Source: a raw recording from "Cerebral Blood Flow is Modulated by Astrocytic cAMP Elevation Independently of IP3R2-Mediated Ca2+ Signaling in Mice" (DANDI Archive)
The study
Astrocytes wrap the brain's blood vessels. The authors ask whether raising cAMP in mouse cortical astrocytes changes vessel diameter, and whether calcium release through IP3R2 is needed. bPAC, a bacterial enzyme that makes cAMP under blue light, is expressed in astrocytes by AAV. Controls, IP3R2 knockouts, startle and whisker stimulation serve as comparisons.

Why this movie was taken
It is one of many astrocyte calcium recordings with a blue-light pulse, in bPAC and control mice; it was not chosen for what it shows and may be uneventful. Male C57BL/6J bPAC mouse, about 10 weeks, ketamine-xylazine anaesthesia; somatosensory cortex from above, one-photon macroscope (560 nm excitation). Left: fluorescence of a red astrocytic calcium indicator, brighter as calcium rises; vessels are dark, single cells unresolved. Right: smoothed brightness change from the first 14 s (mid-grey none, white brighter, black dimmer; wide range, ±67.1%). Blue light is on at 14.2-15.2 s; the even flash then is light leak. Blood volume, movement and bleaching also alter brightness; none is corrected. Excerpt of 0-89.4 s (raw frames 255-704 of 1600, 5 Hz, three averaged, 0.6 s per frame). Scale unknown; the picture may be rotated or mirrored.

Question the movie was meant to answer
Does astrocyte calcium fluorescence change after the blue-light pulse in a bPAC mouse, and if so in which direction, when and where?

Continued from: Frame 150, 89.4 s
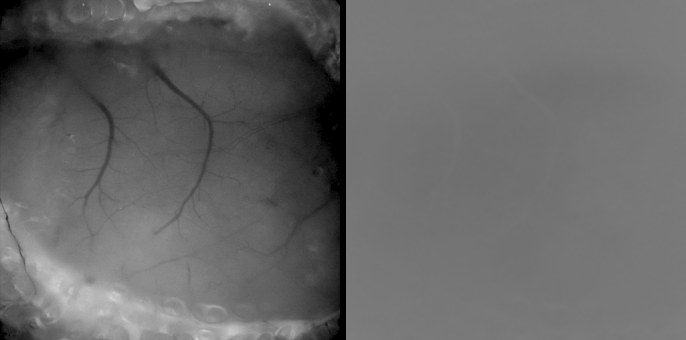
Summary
Cortical astrocytes hold calcium low by pumping it into the endoplasmic reticulum and out of the cell, and can raise it quickly by releasing stores. Under anaesthesia they show no large calcium event before the blue pulse at 14.2 s. The field-wide step at 14.4 s is mainly light leak. A rise beyond the leak is just visible in central cortex at 15.0 s. By 15.6 s, with the light off, the indicator is about 22% brighter centrally and nearly as much in an elongated patch beside the upper part of the larger vessel. The rise strengthens in place, to 44% at 16.2 s and nearly 60% at 16.8 s, and central cells reach the map's 67% ceiling from about 17.4 to 18.6 s. Calcium then falls without a resolved front, to about 31% at 23.4 s and 17% at 27.6 s. A slow, nearly linear tail leaves about 9% at 43.2 s and 5% at 54.0 s. The central signal crosses baseline near 68 s and sits roughly 8% below it by 89.4 s. The large vessels show no resolvable width change. cAMP made by bPAC probably triggered the rise; store release was not observed directly.

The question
Yes: astrocyte calcium fluorescence rises strongly after the pulse. The rise begins within about a second of light onset, peaks near 18 s across most of the exposed cortex, and is largely gone within a minute. The 15.6-18.6 s frames show it best, because the signal grows after light-off, the bone or cement margins brighten less and the vessels stand out as weaker lines. The movie answers direction, timing and broad location clearly, except that display saturation hides the true central peak. The late dip, which starts at the upper margin near 53 s and covers the exposed cortex by 81 s, is ambiguous between calcium undershoot, bleaching, blood volume and drift. Cause is supported but not settled: one control mouse given the same pulse showed only the leak, while five other or repeat bPAC recordings would be needed as a group, with IP3R2 knockouts, to establish cAMP's role and the release route.

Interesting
First, the centre and the patch rise together, within the 0.6 s frame time, and all regions keep nearly fixed proportions during the climb. I am fairly sure of this; it argues for a trigger made in every cell at once and against a relayed wave. Faster imaging and a small, moved light spot would test it.

Second, recovery speed differs by place. Central cortex has a time constant near 5.3 s and tissue below the smaller vessel nearer 7 s, although that tissue rose less. Slower clearance, longer release or deeper cells could explain it. The difference is clear here, its cause unknown; cellular-resolution imaging and expression histology could separate these.

Third, fast recovery gives way from about 26-28 s to a slow decline of about a third of a percent per second that runs straight through baseline into the late dip. The tail and the dip may therefore be one process, such as fading cAMP-supported release plus drift or bleaching. Bleaching at the pre-pulse rate would give only about 1%, so it is not the whole answer. A cAMP sensor, a calcium-insensitive red fluorophore, haemodynamic correction and longer imaging would help.

